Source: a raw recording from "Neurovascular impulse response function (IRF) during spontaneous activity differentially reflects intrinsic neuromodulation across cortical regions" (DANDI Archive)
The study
The authors image the dorsal cortex of awake, head-fixed mice through a wide-field microscope, without stimulation, and ask whether the coupling between neuronal activity and blood vessels depends on neuromodulators and arousal, and differs across regions.

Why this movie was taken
It is one of many spontaneous-activity runs, not chosen for what it shows. Male Thy1-jRGECO1a mouse, about 400 days old; one of two imaged hemispheres, front up, midline at right. Four panels of the same field, left to right: neuronal calcium (jRGECO1a dF/F), acetylcholine (GRAB-ACh dF/F), total hemoglobin change (blood volume), deoxyhemoglobin change; brighter means more. Each has its own fixed grey scale; black is outside the brain mask. The excerpt lasts 28 s, 141 frames, 0.2 s apart, each averaging two frames of a processed change-from-baseline movie, lightly smoothed. Single cells are not resolved; scale not recorded. Vessel outlines or dimming in panels 1-2 can be artefacts; no motion or bleaching correction was added. Pupil diameter (fraction of eye diameter; run median 0.43) was about 0.35 until 4 s, 0.55 by 9 s, 0.60 at 15-20 s and 0.50 at the end; whisking stayed at 0.03-0.11 of run maximum.

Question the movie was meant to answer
How do calcium, acetylcholine and the two hemoglobin signals vary over time and across the cortex, and how do they relate to each other and to pupil size?

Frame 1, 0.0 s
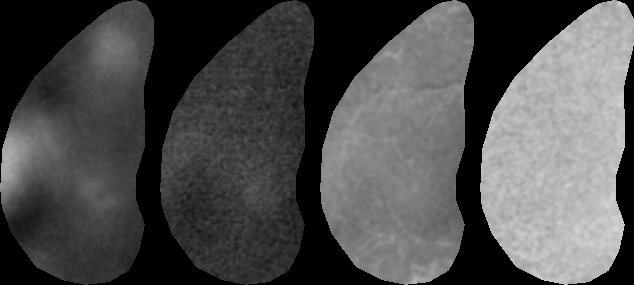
The dorsal cortex of this awake mouse couples three systems. Excitatory pyramidal neurons, mainly the Thy1-driven population carrying jRGECO1a, report summed local spiking and dendritic calcium. Basal forebrain cholinergic axons release acetylcholine, sensed by GRAB-ACh. Pial and penetrating arteries, capillaries and veins supply oxygen. In other work, active neurons, interneurons and astrocytes dilate arterioles, so blood volume rises over about a second or two and inflowing oxygenated blood washes out deoxyhemoglobin. Acetylcholine and noradrenaline, which rise with arousal and pupil size, change firing patterns and can act on vessels. The run asks how tightly these signals track each other without a stimulus.

The cortex starts in a low-arousal state: the pupil is about 0.35, below the run median, and acetylcholine is low nearly everywhere, lowest posterolaterally. Neurons are nevertheless active in local pools, strongly at the lateral edge, probably lateral somatosensory cortex, and more weakly in frontomedial, probably motor, cortex, with quiet territory between and behind them. Blood volume is slightly above baseline and fairly even, a little raised along some surface vessels. Deoxyhemoglobin is also close to baseline (about -0.4 uM); it looks high only because its scale reaches much further down than up. Neither hemoglobin map copies the calcium patches, as expected if vessels lag, though one frame cannot establish that.

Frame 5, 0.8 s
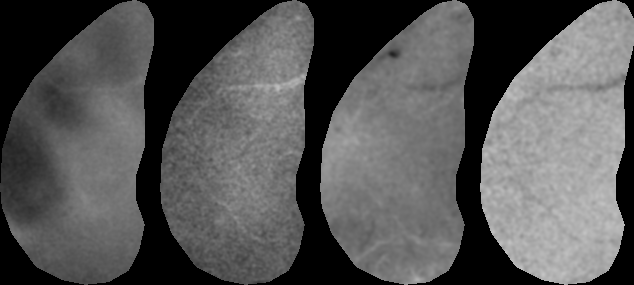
Cortical excitatory neurons turn local activity into a brief, wide activation, then the lateral pool falls silent. Lateral calcium peaks near 0.2 s. By 0.4 s calcium is raised over most of the hemisphere, including an oblique band just medial to that pool, but by 0.6-0.8 s lateral cortex is below its neighbours while medial and posterior cortex stays moderately active. Recruitment within about 0.2 s suggests corticocortical or thalamocortical spread, with the lateral silence probably reflecting synchronous inhibition or withdrawn drive.

Acetylcholine follows, climbing from 0.4 s and reaching nearly the whole cortex by 0.8 s, which suggests diffuse basal forebrain release. The pupil is still small, so this is not yet sustained arousal. The anterior transverse vessel, probably a draining vein, brightens in GRAB-ACh as it loses deoxyhemoglobin, so that outline is probably residual hemoglobin absorption; the diffuse rise is less easily explained that way.

Blood volume increases only faintly in lateral cortex. Deoxyhemoglobin dips by less than 1 uM in tissue but by 2-3 uM in the anterior vein, already by 0.8 s. That is early for a response to this burst, so a change in flow already under way probably contributes.

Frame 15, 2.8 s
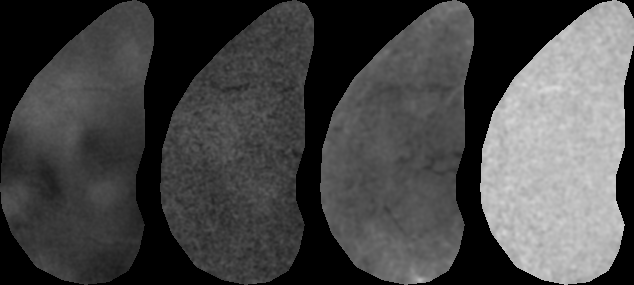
The cortex completes a small hyperemic response to the earlier burst, then loses blood volume to well below where it began. Lateral blood volume peaks at about 1.2 s, roughly a second after the lateral neurons peaked and while many of them are still quiet, which fits delayed arteriolar dilation. Volume then falls across the whole hemisphere, by about 2.4 uM on average by 2.8 s, a shared loss that no local calcium change explains; lower pressure or widespread constriction could cause it. Deoxyhemoglobin reaches its low in tissue and in the anterior transverse vein together, at 1.8-2.0 s and deepest in the vein, and is back at baseline by 2.8 s. With no clear delay from tissue to vein, the washout looks shared rather than handed on from the lateral burst alone.

Pyramidal activity continues to move between pools: the band medial to the silent area is active at 1.2-1.4 s, the lateral edge recovers at 2.2 s, a compact lateral pool fires at 2.6 s, and calcium is low in most areas by 2.8 s. The band gains no distinct later blood-volume rise, so coupling is not one-to-one here. Acetylcholine also falls widely by 2.8 s, with the pupil still small: a transient, not sustained arousal.

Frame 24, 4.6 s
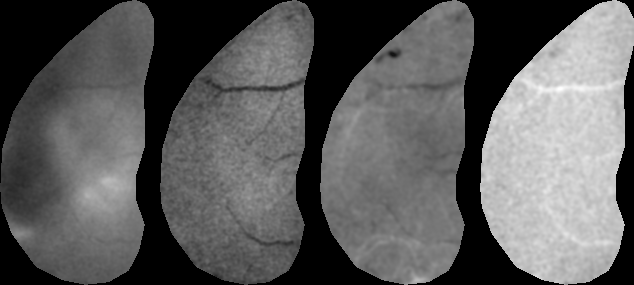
Lateral neurons fire a second synchronous burst and fall silent, and activity then moves to medial cortex as cholinergic tone rises. Lateral calcium climbs from 3.0 s, peaks at 3.4 s and reaches its floor by 4.0 s, again suggesting a burst followed by inhibition or withdrawn drive. By 4.6 s the strongest pool is posteromedial, probably retrosplenial or parietal cortex.

Acetylcholine stays low until 4.0 s, then rises by 4.4-4.6 s, most in frontal and medial cortex, as the pupil begins to dilate. This may be the onset of arousal. Frontal calcium rises little, so crosstalk alone is unlikely.

The lateral burst gains a local hyperemia: lateral tissue and its surface vessels, probably arteries, add about 1.3 uM of blood volume between 3.4 and 4.0 s, while medial cortex gains almost none. A posterior arching vessel began filling by 3.4 s, too early to be driven by this burst. Deoxyhemoglobin meanwhile refills the anterior and posterior draining veins by 3.2 s, with hemisphere blood volume still low, a return to greater oxygen extraction. Their outlines now darken in GRAB-ACh, supporting hemoglobin absorption. By 4.6 s volume also begins to rise over most of the hemisphere.

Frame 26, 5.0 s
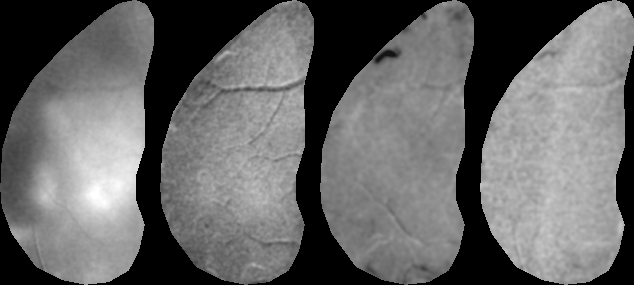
Excitatory neurons of posteromedial cortex go from scattered activity to a strong, broad activation as the animal arouses. Two small calcium foci merge into one intense pool by 4.8 s, recruitment reaches much of medial cortex by 5.0 s, and a second pool switches on at the inner edge of the silent lateral area. Its separate appearance suggests corticocortical or shared thalamic drive rather than a continuous wavefront. Frontomedial and most lateral neurons stay quiet, so this is not a uniform arousal response.

Blood volume is already rising. A broad step at 4.6 s coincides with the first calcium rise and is too early to be its product; by 5.0 s medial cortex has gained about 2.5 uM since 4.4 s against about 0.6 uM laterally, so a regional hyperemia is emerging. Deoxyhemoglobin drops almost everywhere by 4.8 s and keeps falling, regardless of local activity, so a systemic or arousal-linked rise in flow probably adds to local coupling. Paired bright and dark vessel edges at 5.0 s indicate brain motion, perhaps a postural shift, which may exaggerate the abruptness.

Acetylcholine keeps rising while the pupil widens. Its frontal rise, where calcium is low, supports broad basal forebrain release; the posteromedial part overlaps the calcium pool and could include a little crosstalk.

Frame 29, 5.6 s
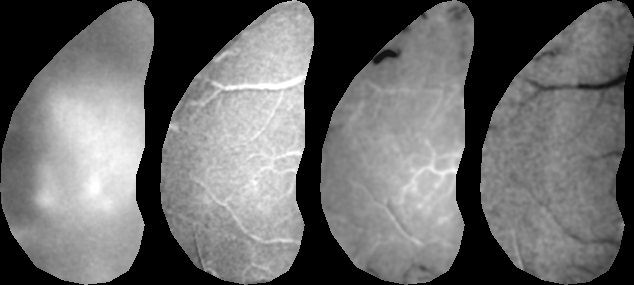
Posteromedial cortex now produces a clear local hyperemia. Its excitatory activity spreads forward through medial cortex and stays intense to 5.6 s, about 12% above baseline, easing only slightly after 5.4 s as two foci stand out; lateral neurons stay relatively quiet. Near the midline, a branching set of surface vessels, probably pial arteries, fills continuously from 5.0 s and is strongly raised by 5.6 s, along with nearby tissue. The vascular rise trails medial calcium by a little under a second, which fits arteriolar dilation driven by local neurons, though arousal-linked neuromodulators could contribute.

Deoxyhemoglobin keeps falling across the hemisphere, most in medial cortex. The anterior transverse vein becomes clearer than its surroundings by 5.2 s, while the midline arteries are already filling, so its washout fits the same rise in inflow, part local and part shared.

Acetylcholine rises widely, including in frontal cortex, where calcium climbs only to about 3%, consistent with growing cholinergic tone as the pupil widens. Bright vessel outlines show that hemoglobin correction is incomplete, so part of this rise may be hemodynamic.

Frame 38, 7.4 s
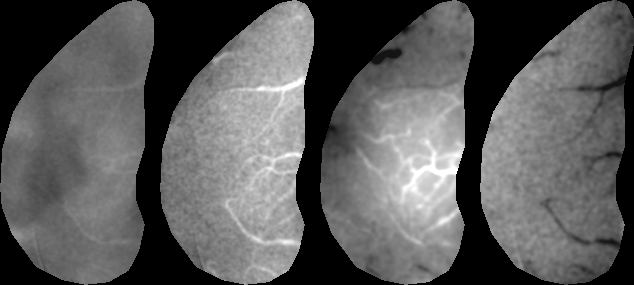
Excitatory neurons of medial and posteromedial cortex hold a strong activation for about two seconds, then fall quiet together while their blood supply stays high. Calcium stays near 12-13% until 6.8 s, with only a shallow dip at 6.4 s, and collapses to about 3% by 7.4 s. Sustained thalamic or recurrent drive, ended by inhibition or withdrawn input, would produce this.

The midline pial arteries and their more lateral branches fill to about 6.4 s, where parts reach the top of their scale, and blood volume remains high around them at 7.4 s, outlasting the firing as slow arteriolar relaxation would. From 6.6 to 7.2 s volume dips across the hemisphere, to below baseline in lateral and frontal cortex and by nearly 2 uM even medially, perhaps through arousal-linked constriction or a brief pressure drop.

Deoxyhemoglobin is lowest around 6.6 s, then rebounds in tissue and in the lateral part of the anterior vein, while its midline trunk and the posterior vein stay cleared. The volume dip and the rebound fit a brief fall in inflow.

Acetylcholine peaks around 6.2-6.8 s, including frontally, where calcium reaches only about 4%, then declines while the pupil is still widening; pupil size and cholinergic tone therefore separate here.

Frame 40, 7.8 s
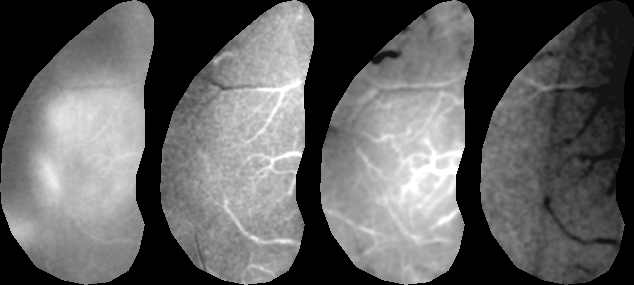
Excitatory neurons in the territory silenced after the lateral bursts now fire again. A small focus appears there at 7.6 s, and by 7.8 s it is an intense oblique band, joined by a separate anterior pool and broad medial activation. Frontal and most far-lateral neurons stay low, so this is a regional, probably somatosensory, recruitment. A postural movement could supply the drive, but whisking is low and spontaneous rebound from silence is also possible.

The midline arteries remain full from the earlier activation; this burst is too recent for its own hyperemia. Blood volume nevertheless rebounds across the hemisphere, so the preceding dip was brief, which argues against a slow noradrenergic constriction as its cause.

Deoxyhemoglobin falls with that rebound, by about 2 uM laterally and 2.6 uM medially within 0.4 s, so most of the change fits renewed inflow, although it is abrupt enough for motion to contribute. A ruler-straight edge, with about 1 uM more loss on its midline side, is not tissue, so the medial depth is less certain. The lateral anterior vein now carries more deoxyhemoglobin than the tissue around it, as expected if it still drains blood from before the rebound.

Acetylcholine stays raised medially but falls laterally, where hemoglobin absorption may contribute.

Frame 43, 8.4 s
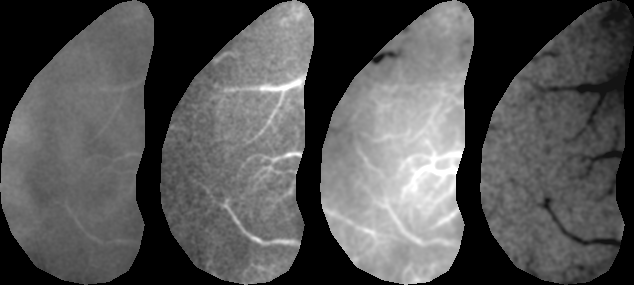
Excitatory neurons across medial and somatosensory cortex stop firing almost together, ending the latest surge while its blood supply stays high. The oblique band and the medial activation persist at 8.0 s, with the anterior pool already fading, then collapse by 8.2 s. By 8.4 s calcium is low nearly everywhere and lowest around the former band, while the far-lateral edge becomes active again. As after earlier bursts, synchronous inhibition or withdrawn drive probably ends it; indicator decay means spiking fell somewhat earlier.

Midline pial arteries are fullest around 8.0-8.2 s and ease only slightly by 8.4 s, with many at the top of their scale. Volume also rises diffusely in lateral and frontal tissue, without a distinct patch over the band, so local coupling to that burst is not yet separable from earlier hyperemia or recovery from the brief dip.

Deoxyhemoglobin stays low throughout. The lateral anterior vein keeps clearing until 8.4 s, after the tissue around it has levelled off, which fits oxygenated blood passing from tissue into the vein. The straight edge has faded, as a recording artefact would.

Medial acetylcholine signal falls alongside calcium as the pupil widens, so fading crosstalk may contribute a little to the decline.

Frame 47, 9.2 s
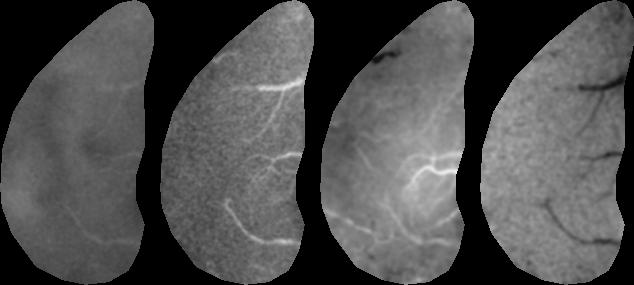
The cortex is coming down from its hyperemia while most excitatory neurons stay quiet, so tissue oxygen extraction is catching up with falling flow. Deoxyhemoglobin rises throughout the tissue, somewhat earlier laterally than medially. The anterior transverse vein refills from its lateral end toward the midline, where its trunk is still cleared at 9.2 s. That order fits less oxygenated blood draining from capillaries toward the midline sinus.

Blood volume falls in frontal and lateral tissue, mostly from 8.8 s, while the midline pial arteries empty more slowly, their finer branches fading first. The former oblique band shows no distinct volume rise about a second after its burst, so that activation again lacks a clear local hyperemia. Arousal-linked constriction could hide one, or simply speed the return.

Far-lateral neurons fire a clear burst at 8.6 s (about 4%) and a weaker one at 9.0 s, beside quieter cortex. Acetylcholine drifts slightly down medially even though the pupil is near 0.55, and its vessel outlines shrink as deoxyhemoglobin returns, supporting hemoglobin contamination.

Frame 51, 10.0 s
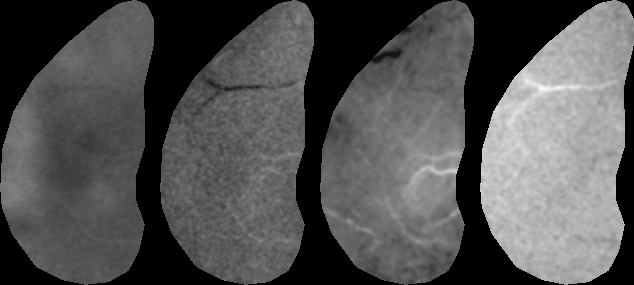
The cortex moves from oxygen surplus back toward baseline extraction as flow subsides. Deoxyhemoglobin climbs in tissue throughout the hemisphere, reaching baseline laterally while medial tissue remains about 1 uM below it. Deoxygenated blood advances along the anterior vein: its lateral tributaries and lateral trunk fill by 9.6-9.8 s, and the signal nears the midline by 10.0 s. This orderly progression supports venous transit rather than motion. The vein shows no matching volume gain, so its blood has changed oxygenation. The midline-side branch and posterior veins merely lose their washout, perhaps because they drain the medial territory where arteries still hold extra volume, though tissue there is emptying.

Far-lateral excitatory neurons reactivate from 9.4-9.6 s and form a sustained strip by 9.8-10.0 s, while cortex just medial falls quieter. This is too local and late to explain the global deoxyhemoglobin rise. Lateral blood volume merely holds steady while medial volume falls, so a small lateral response cannot be separated from the general decline.

Acetylcholine shows no clear new surge despite the wide pupil. The anterior vein's switch to a dark GRAB-ACh outline mirrors its deoxyhemoglobin gain, again indicating absorption.

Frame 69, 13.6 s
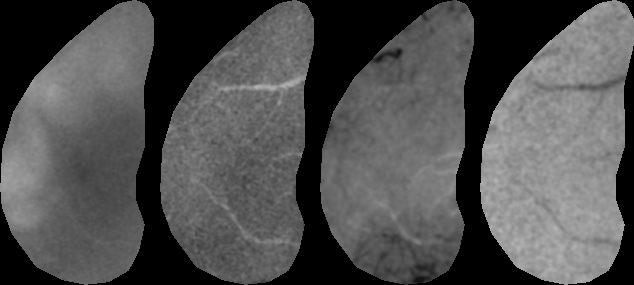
The cortex runs another cycle of extraction and washout, starting with tissue near baseline and the anterior vein rich in deoxyhemoglobin. Tissue deoxyhemoglobin levels off around 10.4-10.8 s, with that vein filled to the midline, while blood volume shrinks and the midline arteries fade. The lateral strip pauses at 10.6 s, then fires on and off until a stronger burst at 11.8-12.0 s, with no distinct lateral hyperemia.

At 12.2 s activity switches to medial cortex, with foci just inside the lateral territory and posteromedially, and by 12.4 s the lateral territory is quiet. An anterolateral pool follows from 12.8 s, and the lateral strip returns at 13.0-13.6 s over quiet medial cortex. Blood volume recovers modestly and broadly at 12.4-13.0 s; tissue deoxyhemoglobin drops from 12.6 s and the anterior and posterior veins clear further by 13.6 s, tissue slightly before veins. Its hemisphere-wide extent suggests shared vascular control beyond local neurons.

Acetylcholine jumps at 12.2 s, most frontally, in the same instant as medial calcium. Deoxyhemoglobin has not yet fallen and frontal calcium is low, so genuine release is likely. The later bright vein outlines remain hemoglobin contamination.

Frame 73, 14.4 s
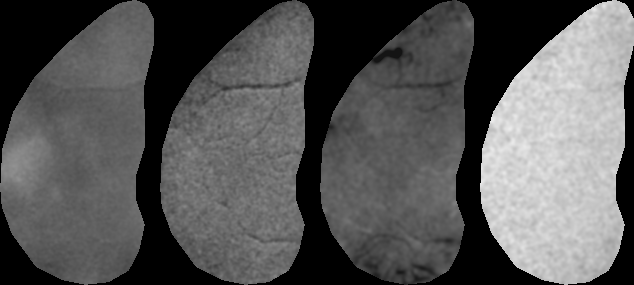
The cortex abruptly loses its oxygen surplus: blood volume falls across most of the hemisphere while deoxyhemoglobin rises everywhere within 0.8 s. Falling inflow with continuing oxygen extraction fits both changes, and the midline arteries and posterior arching vessel fade together. Arousal-linked noradrenergic constriction or a drop in blood pressure could do this, but such speed and uniformity leave motion or lighting as possible contributors. The anterior vein loses its washout laterally by 14.0 s and near the midline by 14.4 s, as deoxygenated blood arriving from tissue would produce. Its sudden volume loss at 14.4 s may be partly optical.

Lateral excitatory neurons stay active throughout, shrinking from a strip to a posterolateral focus, then shifting forward into a compact pool, while medial neurons recover only weakly. This sustained firing gains no local hyperemia, so the shared vascular decline overrides or masks local coupling.

GRAB-ACh vessel outlines flip from bright to dark as deoxyhemoglobin rises, so the slight tissue brightening at 14.4 s is not secure evidence of acetylcholine release.

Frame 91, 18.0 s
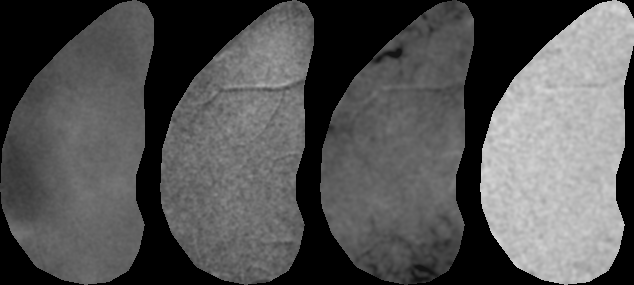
Lateral and medial excitatory neurons often take turns, while acetylcholine fluctuates under a steadily wide pupil. Medial and posteromedial neurons fire together at 14.6 s (about 4%). The lateral strip is then active over quiet medial cortex, strongest at 15.2 s, and falls silent as medial activity returns at 16.0 s; it bursts strongly at 16.8 s and is silent again by 17.4 s. A weak focus just behind the anterior vein follows, then broad medial activity at 17.8-18.0 s. Reciprocal inhibition or alternating thalamic drive could produce this.

Acetylcholine is low at 15.6 and 17.4 s and jumps at 14.6, 16.0 and 17.8-18.0 s, each time with medial calcium rather than with the lateral bursts. The rises are nearly as large or larger in frontal cortex, where calcium is low, and in a similar system jRGECO1a contributed only 3-9% of the signal under GRAB-ACh excitation [PMC11177117], so crosstalk is too small and real release is likely. Pupil size misses these fluctuations.

Deoxygenated blood fills the anterior vein at 15.0 s and largely clears by 15.6 s, as tissue deoxyhemoglobin eases after a slight, diffuse volume recovery. Volume shows no distinct lateral patch after the 16.8 s burst and declines by 17.8 s, so local coupling remains weak here.

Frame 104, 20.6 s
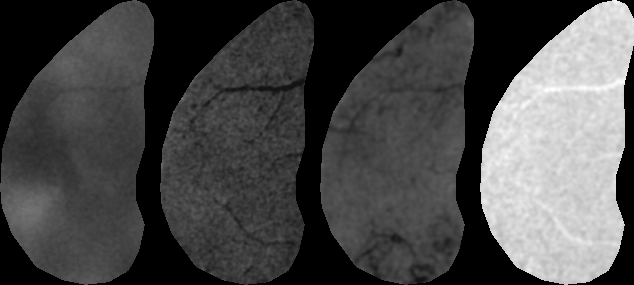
The cortex ends this interval in high oxygen extraction, with acetylcholine low and lateral neurons still bursting. The lateral strip fires at 18.4-18.6 s over quiet medial cortex; activity moves into the oblique band just medial by 18.8 s and spreads broadly by 19.0-19.2 s, with lateral and medial neurons now active together. A lateral burst of similar strength at 19.8 s then shifts backward, leaving a posterolateral focus behind silenced lateral cortex at 20.6 s, consistent with corticocortical propagation or sequential thalamic drive.

Deoxyhemoglobin falls in tissue and the anterior vein together by 18.8 s, without a volume gain; vessel edges paired bright and dark in that frame show some motion, so motion or systemic change may contribute. Deoxyhemoglobin then rises from 19.8 s in tissue and in the anterior and posterior veins together, while blood volume declines, fitting a shared fall in inflow with continuing extraction. No lateral hyperemia follows yet.

Acetylcholine is low at 18.4-18.6 s, jumps at 18.8 s with medial calcium, then falls widely by 20.6 s. Hemoglobin absorption probably exaggerates that fall, but reduced release may contribute as the pupil leaves its plateau.

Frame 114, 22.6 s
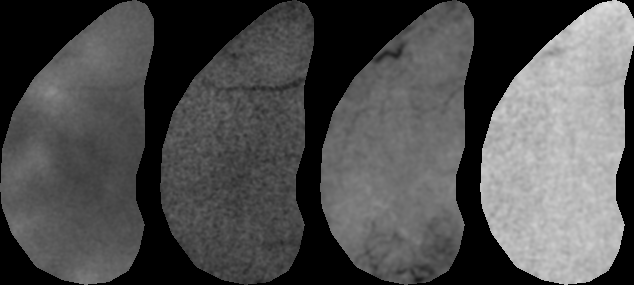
The cortex reaches peak oxygen extraction and then receives a broad inflow of blood. Deoxyhemoglobin climbs in tissue and draining veins until 21.6 s, with the anterior vein at the top of its scale; blood volume then rises across the hemisphere by 22.2-22.6 s, slightly more posterolaterally, as deoxyhemoglobin falls. The volume gain comes about a second after posterolateral neurons peak at 21.2 s, so some local coupling is possible, but its extent favours shared vascular control. The anterior vein clears only 0.1-0.3 s behind the tissue, so the whole field responds almost as one.

Excitatory activity shifts from the posterolateral pool, with small posteromedial and frontomedial foci, forward into the lateral strip by 21.6 s. Broad medial activation follows at 22.0 s over silenced lateral cortex, then a compact anterolateral pool at 22.4-22.6 s.

Acetylcholine rises briefly at 21.8-22.0 s, most frontally, then falls. Deoxyhemoglobin is still high and the vein outline still dark, so washout cannot easily explain the rise; release is plausible, with motion also possible.

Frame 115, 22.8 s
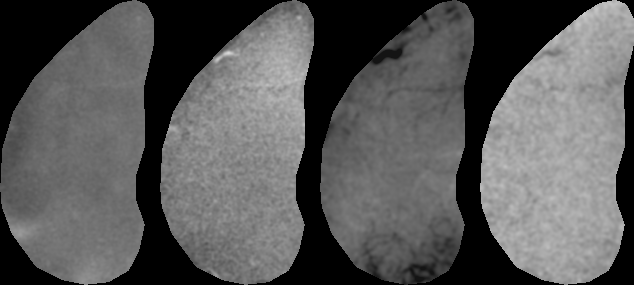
Acetylcholine signal and medial calcium jump together over much of the cortex. Within 0.2 s GRAB-ACh rises by nearly 3% in frontal and medial cortex and medial calcium by about 3%. jRGECO1a crosstalk on that scale would add only a few tenths of a percent, judging by a similar system [PMC11177117], so the acetylcholine rise is not a copy of the calcium. A cholinergic burst is plausible: in other work, basal forebrain axons fire sharply at the onset of small face movements [PMC10238096], although whisking is low here. An anterolateral surface vessel turns bright in GRAB-ACh, so slight brain motion probably also adds to the jump and its size is uncertain.

Blood volume falls in lateral and frontal cortex and hardly changes medially, while deoxyhemoglobin continues the decline under way since 21.6 s. The volume reversal is quick, so I trust the preceding inflow less.

Excitatory activity also rearranges. Calcium in the anterolateral pool halves, about as fast as jRGECO1a itself decays in Thy1 mice [PMC6181368], so those neurons stopped firing abruptly. Far-lateral cortex stays quiet, and a small posterolateral focus appears, probably neuronal, since it is local and absent from the hemoglobin maps.

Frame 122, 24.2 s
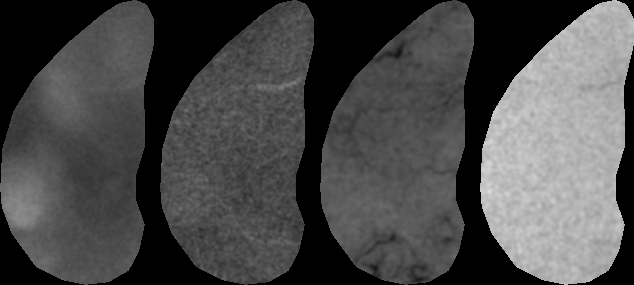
The cortex returns from oxygen surplus to baseline as lateral neurons fire another burst and cholinergic signal fades. After a brief, weak posteromedial focus at 23.2 s, activity switches to an anterolateral pool and the lateral strip by 23.6 s over quieter medial cortex. The strip peaks near 23.8 s, then retreats backward to a posterolateral focus, again suggesting sequential propagation or thalamic drive.

Deoxyhemoglobin is lowest at 23.0 s and begins rising by 23.8-24.0 s, in tissue and in the anterior and posterior veins almost together. By 24.2 s tissue is back near baseline, blood volume has fallen by about 1 uM, and the anterior vein has lost its washout except near the midline. Falling inflow with continued extraction fits this. The lateral burst is too recent to judge its hyperemia.

Frontal GRAB-ACh remains raised until 23.2-23.4 s and declines by 23.6 s while deoxyhemoglobin is still low. That slower decay makes some genuine release during the 22.8 s jump more likely; absorption may deepen the final fall.

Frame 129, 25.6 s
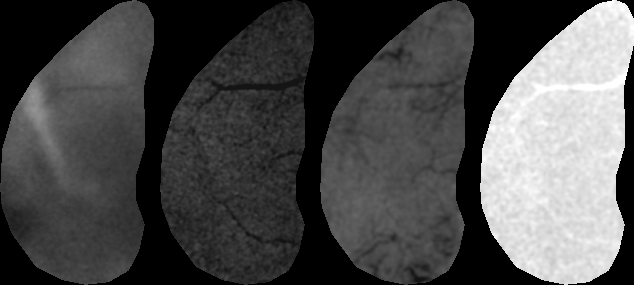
The cortex extracts oxygen faster than inflow replaces it, reaching some of the highest deoxyhemoglobin of the excerpt as cholinergic signal sinks. Deoxyhemoglobin climbs steadily in tissue; in the anterior vein it appears laterally by 24.8 s, along the trunk by 25.2 s and strongly to the midline by 25.4 s, with a posterior vein filling too. This ordered venous filling supports real transit rather than motion. Blood volume stays low, with no distinct patch after the 23.8 s lateral burst, so local coupling again looks weak.

Lateral neurons fall nearly silent by 24.6 s, then reignite posterolaterally at 25.2 s. Activity moves into the lateral strip and inner oblique band by 25.4 s, then forward along that band by 25.6 s as lateral and posterolateral cortex quiets. Sequential corticocortical or thalamic recruitment could produce this.

GRAB-ACh falls widely, including frontally while calcium there rises slightly at 25.6 s. Reduced release is plausible as the pupil shrinks toward 0.50, but the dark vein outlines show that hemoglobin absorption exaggerates the fall.

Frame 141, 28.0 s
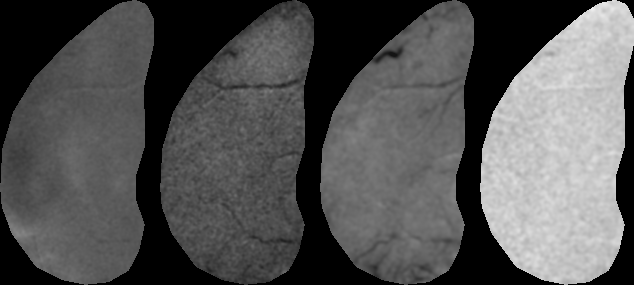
The cortex leaves high oxygen extraction as inflow recovers, and acetylcholine rises after a last lateral burst. Lateral neurons fire at 26.0 s, activity shifts anterolaterally at 26.2-26.4 s, and the lateral strip bursts strongly at 26.8 s alongside a separate frontomedial, probably motor, pool. Both fade by 27.4 s as medial neurons become moderately active over silenced lateral cortex: the familiar alternation.

Deoxyhemoglobin holds until 26.6 s, then falls; the anterior vein loses its excess laterally by 26.8 s and near the midline by 27.2-27.4 s, fitting venous transit. Blood volume recovers laterally first: from 25.6 to 27.0 s it gains about 1.3 uM laterally against 0.9 uM medially, a modest local response to the lateral bursts at 25.4-26.0 s. The 26.8 s burst adds no distinct patch of its own, and by 28.0 s the rise is broad, so shared vascular control again dominates.

GRAB-ACh jumps by 27.4-27.6 s with medial calcium, most frontally, where calcium is already low, so release is likely even as the pupil has shrunk to about 0.50. The sharp anterolateral vessel change suggests some motion. The anterior vein stays dark in GRAB-ACh after its deoxyhemoglobin excess has gone, so absorption by deoxyhemoglobin is not the only source of these outlines.

